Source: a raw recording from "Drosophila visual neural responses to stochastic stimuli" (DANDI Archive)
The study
The authors image the motion-detection circuit in the optic lobe of living fruit flies by two-photon microscopy while the flies view visual stimuli. They alter ion channel expression in single cell types to ask how the timing of inputs to the direction-selective T4 (light-edge) and T5 (dark-edge) cells bears on the speed tuning of motion detection.

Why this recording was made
It is one of many, and was not chosen for what it shows. By its label (T4T5_GC6f_Mi1) this female is a genetic control: Mi1 driver, no manipulation. T4 and T5 carry GCaMP6f, brighter when calcium rises. Left: fluorescence, fixed contrast. Right: dF/F against each pixel's 25th percentile in this clip, -61.3% (black) to +481.4% (white), dim pixels damped. The clip covers 0 to 59.69 s in 195 frames, each averaging 4 raw frames (1-780 of 11199), so fast events are blurred. Times assume 13 Hz; the series header says 3 Hz, taken as an error. Frames appear already motion-corrected, so black margins and jumps can occur; five raw frames were moved back. Stripes or uniform flicker are probably stray stimulus light. The stimulus during this clip, its timing and the scale are not recorded; the picture may be rotated or mirrored.

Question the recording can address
Does T4 and T5 calcium fluorescence change during this minute, and if so where and when?

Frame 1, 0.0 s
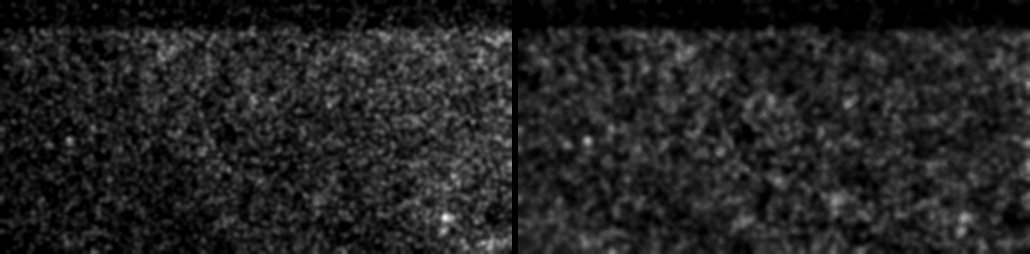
T4 and T5 cells are the first strongly direction-selective neurons in the fly's motion pathway. From other work, T4 dendrites in the medulla compare signals from neighbouring points in space, with Mi1 among the fast excitatory inputs carrying light increments, while T5 does the same for dark edges in the lobula. Their axons sort by preferred direction into four lobula plate layers. Motion in the preferred direction depolarizes the cell, opens voltage-gated calcium channels and so brightens GCaMP6f; the sensor decays over hundreds of milliseconds, so it reports a smoothed version of the voltage. The study changes ion channels in single cell types such as Mi1 to shift input timing, but this control fly should have intact timing.

At this moment the T4/T5 processes show no coordinated calcium response. GCaMP6f signal is faint and grainy throughout the neuropil, somewhat stronger toward one side, and dF/F stays mostly near baseline without a layer or column standing out. Two compact spots are brighter, one of them clearly in the raw fluorescence; they could be active terminals, or varicosities rich in indicator, and a single frame cannot separate these. Most of the grain is probably photon noise, and I cannot assign layers or tell T4 from T5 here.

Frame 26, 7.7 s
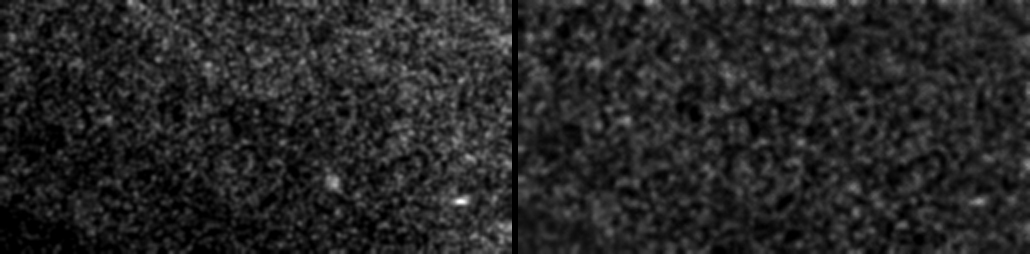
The T4/T5 population still shows no coordinated calcium rise: across 7.7 s no layer or row of neighbouring columns brightens, and most of the neuropil stays near baseline. That fits cells receiving no effective preferred-direction motion, but without the stimulus record, a weak or brief response lost in noise and averaging is equally possible.

A few compact structures persist, probably axon varicosities or other indicator-rich processes. The bright one near the brighter side of the neuropil and a fainter neighbour shift slightly in the same direction, as the tissue would if motion correction left some drift. By 7.7 s the bright one remains strong in fluorescence, yet its dF/F has faded. This suggests that much of its earlier dF/F came from displacement relative to its baseline position, so I now favour an indicator-rich structure over an active terminal there. Toward the dimmer side, a small pair waxes and wanes around 2.5 and 6.5 s; local calcium transients could do this, but so could movement through focus.

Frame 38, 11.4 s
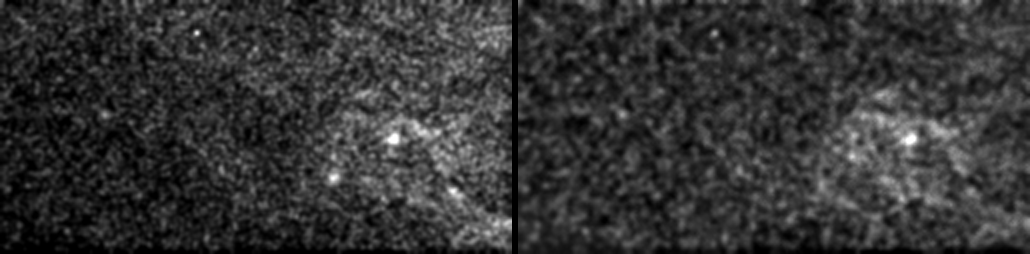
A local group of T4/T5 processes now brightens together, the first calcium response of the clip. A weak patch appears in the brighter neuropil at 11.1 s. By 11.4 s it has risen in both fluorescence and dF/F, with a very bright compact spot, probably an axon varicosity, and fainter spots and strands around it, while the dimmer side stays quiet. Calcium channels opening in the terminals of neighbouring columns would give this, and a rise over a few tenths of a second is fast enough for GCaMP6f.

The whole field has also been brightening since about 9.5 s, including tissue far from the patch. That is probably stray stimulus light rather than calcium. It suggests the screen is getting lighter, as when a light edge enters the fly's view; T4 would then be the likelier responder, though the stimulus is not recorded. Other flies of this dataset, controls included, also light up within about half a second of this time, so a shared stimulus explains the response better than a chance movement. The persistent bright structure near the brighter edge is slightly displaced, but a shift that small would not create the patch.

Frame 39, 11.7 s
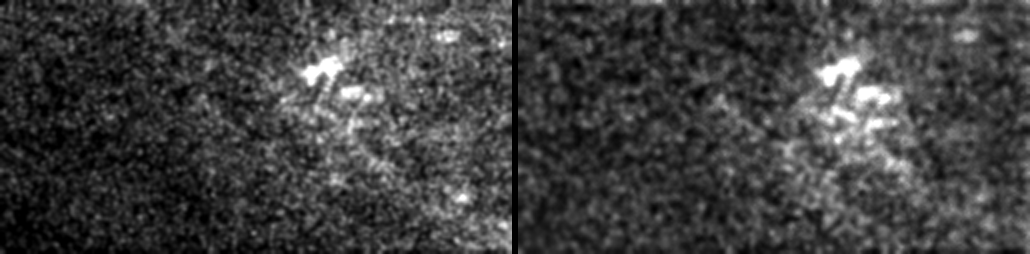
The T4/T5 response has grown much stronger and spread to neighbouring processes toward the dimmer neuropil, as a calcium response passing across retinotopic columns would. Within about 0.3 s, several short, elongated structures just beyond the earlier patch brighten sharply in both fluorescence and dF/F, some joined by thin strands, as expected of axon terminal branches with swellings. Diffuse signal lingers over part of the earlier patch, while most of the dimmer side stays near baseline. An edge sweeping across the visual field would recruit adjacent columns in sequence like this, though without the stimulus record that is a guess.

The compact spot that was brightest at 11.4 s has dimmed in place to roughly 40% of its rise. That is about what GCaMP6f predicts, since its half-decay was near 0.3 s in mouse neurons [PMC5138832]. The new structures do not match the old pattern displaced, and a spot toward the brighter edge barely moves. Tissue movement is therefore a minor contributor at most.

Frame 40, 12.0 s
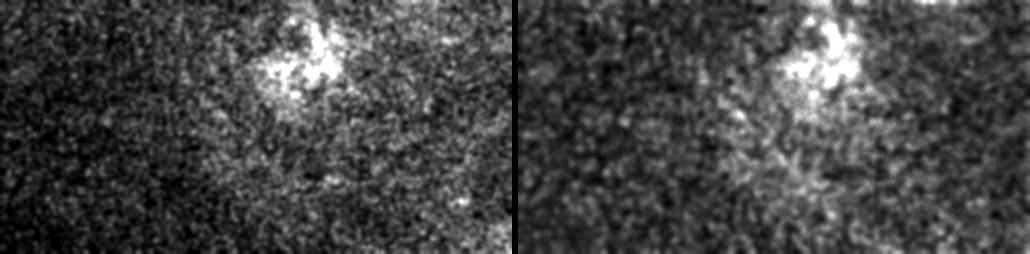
The T4/T5 activity is moving on: one group of terminals stays bright and its neighbours light up as others fade. A two-lobed bright structure lies in nearly the same place as at 11.7 s, now joined by bright branches on its dimmer side and beyond, away from the processes that are fading. A weak, broad haze also rises along the border with the dimmer neuropil, where more distant columns may be starting to respond. Raw fluorescence and dF/F agree. Continued calcium entry into some axon terminals, with nearby columns newly recruited, would give this pattern, and a moving edge could drive it.

The separate elongated processes lit at 11.7 s have fallen within about 0.3 s to roughly a third of their rise, without reappearing nearby. Calcium being cleared and GCaMP6f decaying would leave a trace of about this strength, so a focal shift is not needed. A persistent spot near the brighter edge also holds its position.

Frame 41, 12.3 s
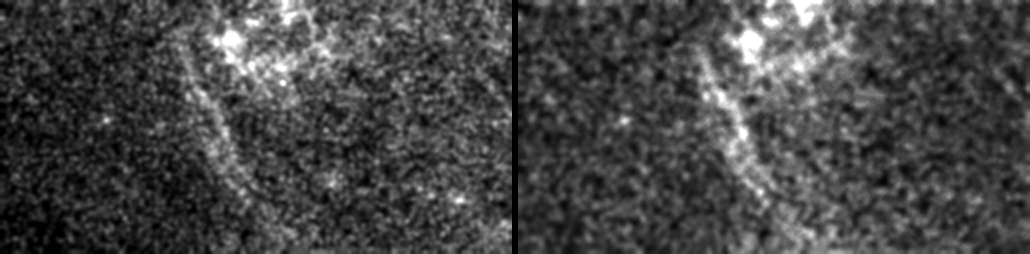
The T4/T5 response now includes a long, narrow strip beside the terminal cluster, as if one activity front has reached many columns at once. By 12.3 s a thin curved band, beaded in places, rises in fluorescence and dF/F along the border between the dimmer and brighter neuropil, just ahead of the haze seen there at 12.0 s. In other work, T4/T5 axons of one preferred direction fill a thin lobula plate layer, so an edge of matching direction could light such a strip; which layer it is, or whether it is a layer at all, remains a guess.

The cluster lit at 12.0 s has dimmed, while a compact spot, probably a varicosity, is bright at its dimmer-side edge, so the cluster is advancing in the same direction as the strip. Small persistent spots elsewhere hold position, and the fading parts dim where they lay, which fits a calcium response passing across the map better than a tissue sheet moving into focus.

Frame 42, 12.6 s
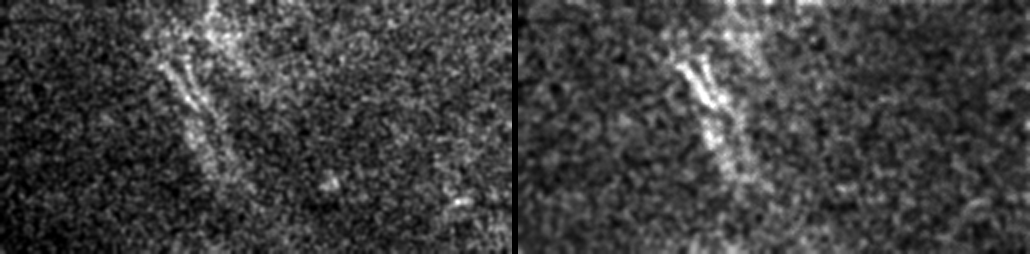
The T4/T5 activity front steps further into the dimmer neuropil, where the strip gives way to separate fine processes. By 12.6 s two thin, nearly parallel strands, probably axon branches, stand out where the strip's upper part approached the cluster, with a beaded stretch further along. They lie beside the 12.3 s path rather than on it. The cluster's compact spot has dimmed, leaving diffuse signal nearby.

The old strip has not slid away: its own path still carries about 60% of its earlier signal, as expected of calcium decaying in place while neighbouring processes are newly driven. Both persistent spots keep their places, although the one near the brighter edge looks drawn out, so small uneven movement continues. Activity spreading to neighbouring axons is therefore the better reading than a tilted sheet of axons crossing the focal plane.

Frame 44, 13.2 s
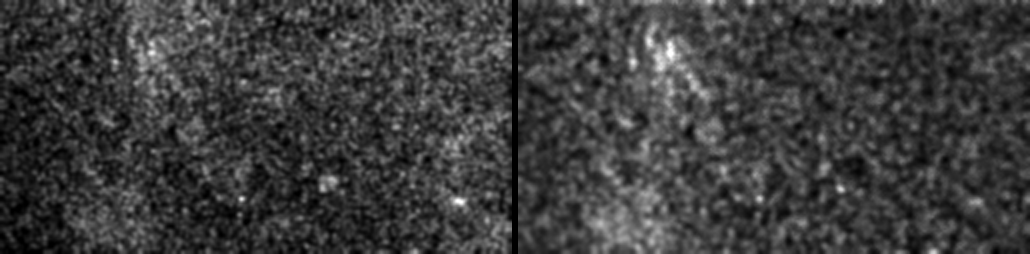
The band of T4/T5 signal keeps travelling into the dimmer neuropil while weakening, as calcium activity passing through successive columns would. The paired strands first give way to a kinked, beaded process slightly further along. By 13.2 s mainly short fragments remain beyond it, probably pieces of axon branches, fainter in raw fluorescence than in dF/F. A separate diffuse patch near the far end of the band shifts the same way and strengthens, as if one broad front crossed both places.

Two persistent spots toward the brighter side stay sharp and in place, whereas a large focal shift of the whole tissue should have dimmed or replaced them. Behind the front, signal falls by roughly half per 0.3 s in place, an ordinary pace for GCaMP6f once calcium entry stops. An edge sweeping across the retinotopic map could do this.

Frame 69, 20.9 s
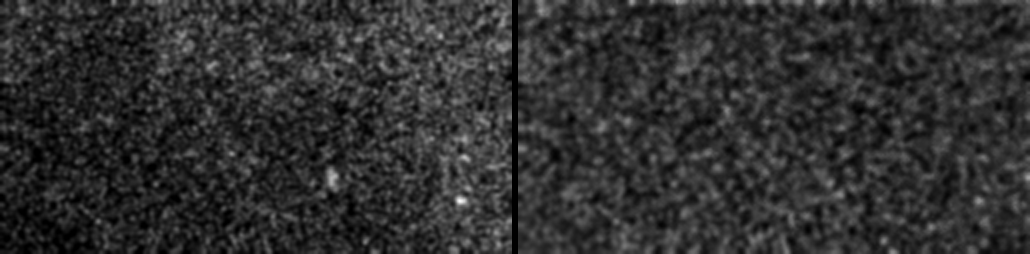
The T4/T5 response ends here: short fragments and a far patch in the dimmer neuropil still flare at 13.5 and 13.8 s, then nothing local stands above the noise from about 14.2 s. The bout therefore ran from about 11.1 to 13.8 s, close to 3 s, and crossed from the brighter to the dimmer neuropil. Calcium channels closing, calcium being cleared and GCaMP6f decaying would end it this way once an edge has passed.

The field as a whole does not return to its earlier level. It stays brighter than before the bout through 20.9 s, declining slowly, and the gain is nearly equal in dim and bright tissue. T4/T5 calcium should scale with the labelled tissue, so this is probably stray light from a brighter screen. In other work T4 and T5 hardly respond to full-field flashes [PMC13211874], which fits cells quiet under steady light.

Tissue still moves: processes near the brighter edge look drawn out at 14.5 and 17.2 s, and a dark margin appears at 19.7 s while the persistent spot there weakens. None of this recreates the patch or band.

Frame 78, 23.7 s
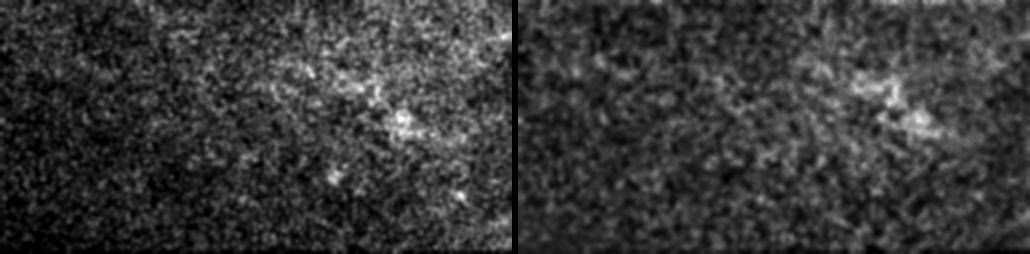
A second T4/T5 response has begun, about 12 s after the first. No process stands out through 22.8 s; by 23.4 s two adjoining compact swellings, probably axon terminals, flare within a diffuse halo. By 23.7 s one has faded to about a third of its rise and the other has dimmed to a softer patch near its old place, while branched processes light up beside it toward the dimmer neuropil. Fluorescence and dF/F agree. These in-place losses suit GCaMP6f decaying once calcium entry stops.

The start resembles that at 11.4 s: a bright focus in the brighter neuropil, then recruitment of neighbours. The field-wide light, high since the first response, has begun to fall. A dark edge following the earlier light one is a reasonable guess, which would favour T5 this time. Two other control flies also show local activity near 23.4 to 24.0 s, so a shared visual event is likelier than movement by this fly. Both persistent spots stay visible and nearly in place throughout.

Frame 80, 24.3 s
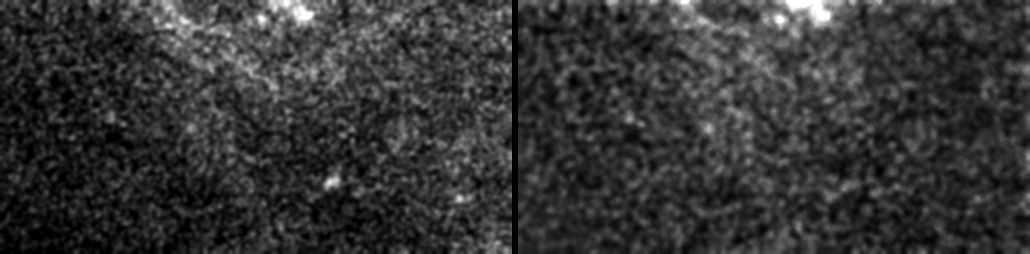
The second T4/T5 response spreads away from its starting point, as successive groups of axon terminals would if an edge crossed neighbouring columns. By 24.0 s the first swelling has nearly faded, while part of the branched process stays bright in place as a two-lobed structure. Haze fills the neuropil between it and the dimmer side, where a beaded strand, probably an axon branch, lights up. By 24.3 s these have faded to a diffuse strip along that border, and a cluster of swellings flares at the edge of the imaged field.

That cluster grew from a weaker signal in nearly the same place at 24.0 s, and both persistent spots hold position, which favours calcium entry. The field edge cuts the cluster off, so its full extent is unknown. The order broadly resembles the first event, so the stimulus probably moved the same way again. The strand keeps about 40% of its signal after 0.3 s, as GCaMP6f decay would allow. The two-lobed structure loses most of its signal in that time, quicker than decay alone predicts, so small local movement may add to it.

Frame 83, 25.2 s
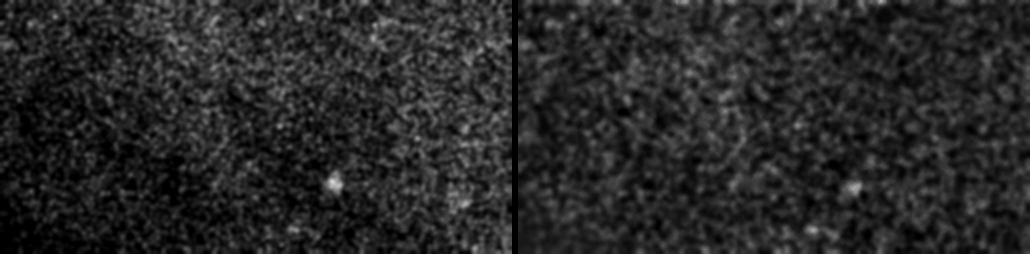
The second T4/T5 response winds down, and it is over or nearly so about 2 s after it began. The terminal cluster at the field edge dims in place, still clear at 24.6 s and almost gone at 24.9 s, as calcium clearance and GCaMP6f decay would have it. Within the cluster, one compact swelling brightens as its neighbour fades without moving, which suggests terminals with separate timing.

At 24.9 s a thin curved process, probably an axon branch, appears at the border with the dimmer neuropil, and only a faint trace remains by 25.2 s. A late strand there also followed the first cluster. About 38% of the area lit in this bout was also lit in the first, several times more than chance, so the same neighbourhood was crossed in the same direction, probably by cells with the same preferred direction. Field-wide light falls through the bout, which fits a dark edge and T5, though nothing here separates T5 from T4 directly.

Of the two persistent spots, the one away from the brighter edge is now the stronger, while the one near it looks weak and drawn out. A slow change of focus could reverse their ranking like this.

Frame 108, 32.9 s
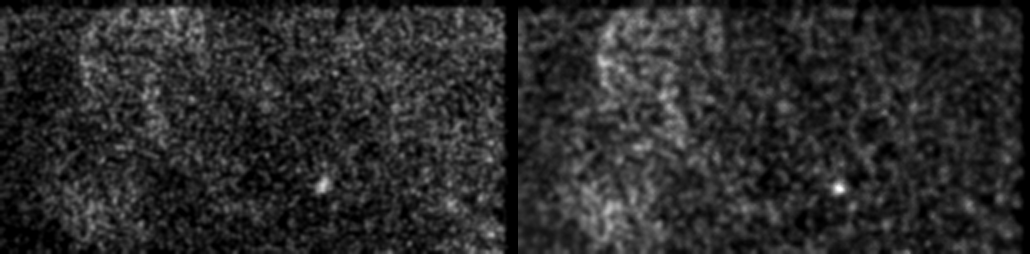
A third T4/T5 response begins in the dimmer neuropil, where the first two ended. The cells rest through 32.3 s; at 32.6 s a few short strands appear at the field edge on the dimmer side, and by 32.9 s two diffuse patches lift fluorescence and dF/F there, one with a curved border and a beaded strand, probably axon branches. Many weakly active processes sharing a visual input could produce this, perhaps in a different set of columns or a different layer.

The uniform light over the field had fallen to a low level by about 27 s and is now rising again, as it did just before the first response. That suggests a brightening screen, perhaps a light edge entering the view from the other side. The onset comes about 9 s after the second, so a simple 12 s repeat of the same response is not supported.

The persistent spot shifts sideways by about the width of a new dark margin, so motion correction may have caused that shift, and the spot's dF/F gain is probably displacement. A shift that small would not create the patches.

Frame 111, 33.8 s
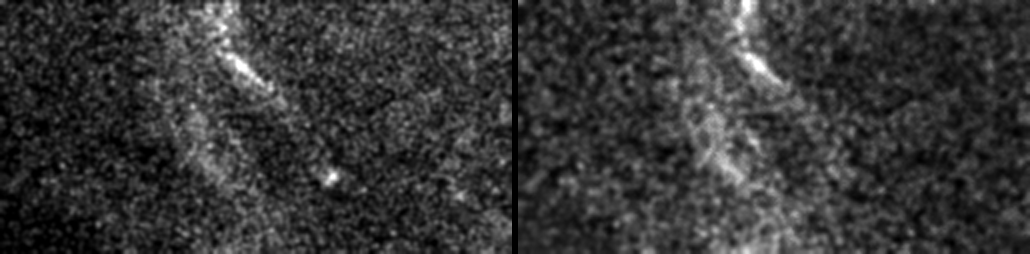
The third T4/T5 response strengthens and travels from the dimmer neuropil toward the brighter side, opposite to the first two. The diffuse patches give way to a beaded strip by 33.2 s, then to two nearly parallel strands, probably axon branches, by 33.5 s. By 33.8 s those strands have softened into haze slightly further along. A thin curved process at the field edge, first clear at 33.5 s, stays bright near its origin as its next segment flares.

An edge moving the opposite way would recruit retinotopic columns in reverse, and cells with the opposite preferred direction should then respond. Uniform light over the field climbs at the same time, so a light edge and T4 are the likelier guess. Other flies of the dataset also respond within about a second of this time, which tissue drifting back through focus in one fly would not explain.

The persistent spot stays compact in fluorescence, arguing against a large whole-field focal shift. It shifts slightly as its dF/F vanishes, which supports displacement as the source of its earlier gain.

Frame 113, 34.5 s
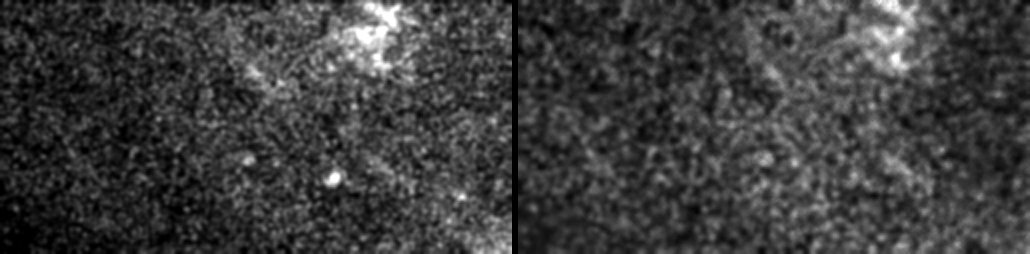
The third T4/T5 response continues toward the brighter side, its activity passing from the thin axon-like process to a branched cluster of terminals. By 34.2 s the process has dimmed at its origin by the field edge while its next segment stays bright. By 34.5 s only a faint trace of that segment remains, almost where it was, and the haze along the border has largely dispersed. This fading in place fits calcium clearance and GCaMP6f decay.

The cluster flares within about 0.3 s further along the same field edge, in fluorescence and dF/F alike, with several swellings joined by short branches. It lies beyond the cluster that dominated the first bout, although the persistent spot is in nearly the same place as then, so largely different terminals are active. Strands first and terminals later reverse the order of the first two events, as an edge moving the opposite way might cause. The field edge cuts the cluster off, so part of it stays unseen.

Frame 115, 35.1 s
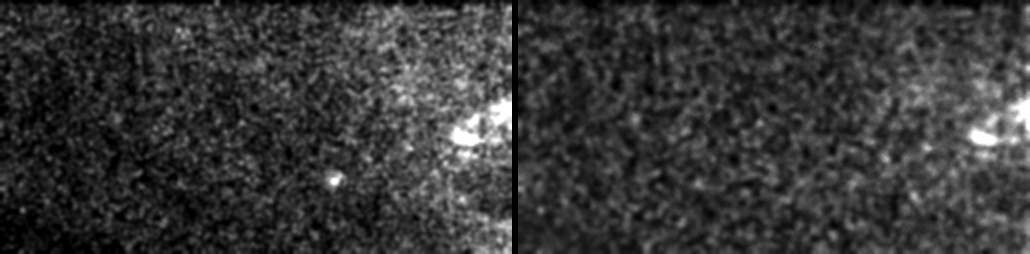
The third T4/T5 response keeps moving into the brighter neuropil, ending this interval in a few very bright terminals at the edge of the imaged field. By 34.8 s the branched cluster has extended in that direction, with its older part still lit and new swellings added beyond it. By 35.1 s the cluster has dimmed to haze, keeping roughly a third of its signal in place, while compact, probably terminal, swellings flare further along in fluorescence and dF/F.

The sequence now runs from strands to branched cluster to compact swellings, roughly the reverse of the first two events. The processes are mostly not the same ones: only about a seventh of the area lit in this bout was lit in the first, little more than chance, and almost none of the area lit in the second was lit again. Tissue passing back through focus should have replayed the same structures backward. Cells tuned to the opposite direction, driven by an edge sweeping back across the retinotopic map, fit better, although the stimulus is not recorded.

The bright persistent spot stays compact and in place, so the whole field has not left focus.

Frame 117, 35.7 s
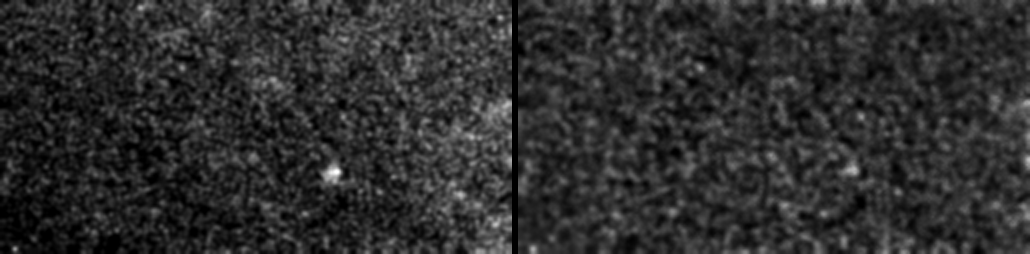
The third T4/T5 response leaves the imaged field or ends here, about 3 s after it was first seen. Its last active swellings, probably axon terminals, fade largely in place. By 35.4 s the inner one has shrunk and dimmed where it lay at 35.1 s, while another flares nearby at the very edge of the field. By 35.7 s the inner one is gone and only weak traces remain at the edge, at both sites lit there at 35.4 s.

This graded loss over about 0.6 s fits calcium clearance and GCaMP6f decay. The late recruitment at the edge continues the spread into the brighter neuropil, so activity may persist beyond view. The field as a whole stays brighter than before the bout, probably from stray light of a brighter screen rather than from lasting calcium.

The persistent spot drifts only slightly, and stays bright in fluorescence as the terminals vanish. That argues against the whole field leaving focus, but not against local tilt. Its weak dF/F return probably reflects displacement.

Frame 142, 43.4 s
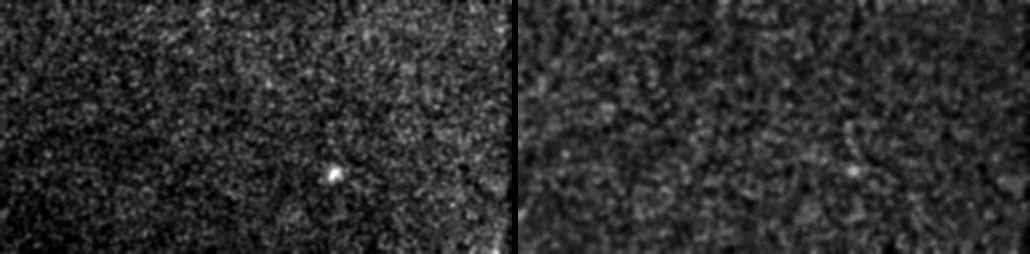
The T4/T5 population returns to rest after the third response and stays there through 43.4 s, with no strip or terminal cluster brightening in fluorescence or dF/F. The faint dF/F unevenness around 39.4 s has gone by 40.9 s and is too weak to count as a response. The earlier events lasted about 2 s or more, so a similar one should have shown here, though a brief or weak response could be missed.

The field nevertheless stays uniformly brighter than it was before the third response, in dim and bright tissue alike, just as after the first. Stray light from a screen left bright by a light edge would do that. The cells are quiet under it, as expected of neurons that respond to motion rather than to steady light. So the activity comes as short bouts separated by roughly 7 to 9 s or more of quiet, in step with changes in the field-wide light, which favours discrete visual sweeps over occasional movements of the fly.

The persistent spot stays bright and compact, changing slightly in shape and position. Its dF/F is strongest around 38.2 s and nearly absent at 40.9 s, when it lies slightly displaced. Displacement remains likelier than calcium, although a lone active varicosity is not excluded.

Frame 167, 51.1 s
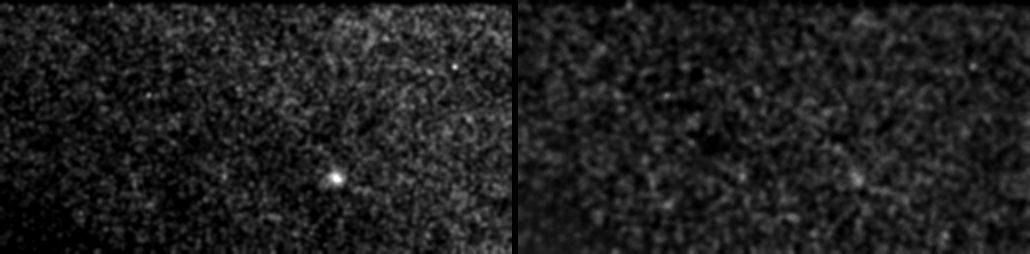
The T4/T5 population produces a fourth, weaker but clear response between about 45 and 47.5 s, travelling toward the brighter neuropil as the third did. A patch brightens at the field edge near the dimmer neuropil by 45.5 s. By 46.5 s a long oblique strand, probably axon branches, lights along the border, and at 46.8 s a branched cluster of swellings, probably terminals, flares further toward the brighter side. The activity then passes to that side's margin and is gone by about 48 s. Signal left behind fades in place over about 0.6 s, as GCaMP6f would.

About two thirds of the area lit here was also lit in the third bout, but almost none in the first or second. The same direction-tuned neighbourhood has probably been driven again. Field-wide light drops steeply as the bout ends, so a dark edge following the light one is the likely stimulus, favouring T5. Other flies of this dataset respond at the same time.

The persistent spot stays bright and nearly in place throughout, so tissue movement does not explain the sequence. Rest then lasts through 51.1 s, when the spot's dF/F fades with a slight displacement, as before.

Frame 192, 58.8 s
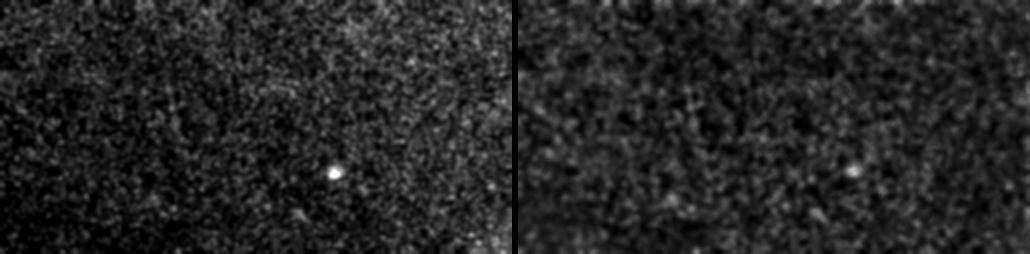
The T4/T5 population stays at rest through 58.8 s: no strip, diffuse patch or terminal cluster rises above the noise in dF/F. A bout lasting about 2 s or more should have been caught, though a brief or weak one could be missed. Quiet since about 48 s now totals over 10 s, close to the rest before the first response, so it need not mean the cells have adapted or lost responsiveness. The field stayed uniformly dim until about 56.5 s and has since been brightening everywhere, as it did before the first and third responses, so another light edge may be entering the view.

One corner of the brighter neuropil gains raw fluorescence from about 53.5 s with little matching dF/F. As the persistent spot also sits slightly displaced from its 51.1 s position, this is probably indicator-rich tissue carried into view, not calcium entry. The spot's dF/F returns with that displacement, again favouring movement. A faint compact neighbour at 57.5 and 58.8 s is too weak to call activity.

So far T4/T5 fluorescence has changed in four bouts, near 12, 24, 34 and 47 s, the first two crossing one way and the next two the other. Calcium driven by moving edges probably explains most of this.

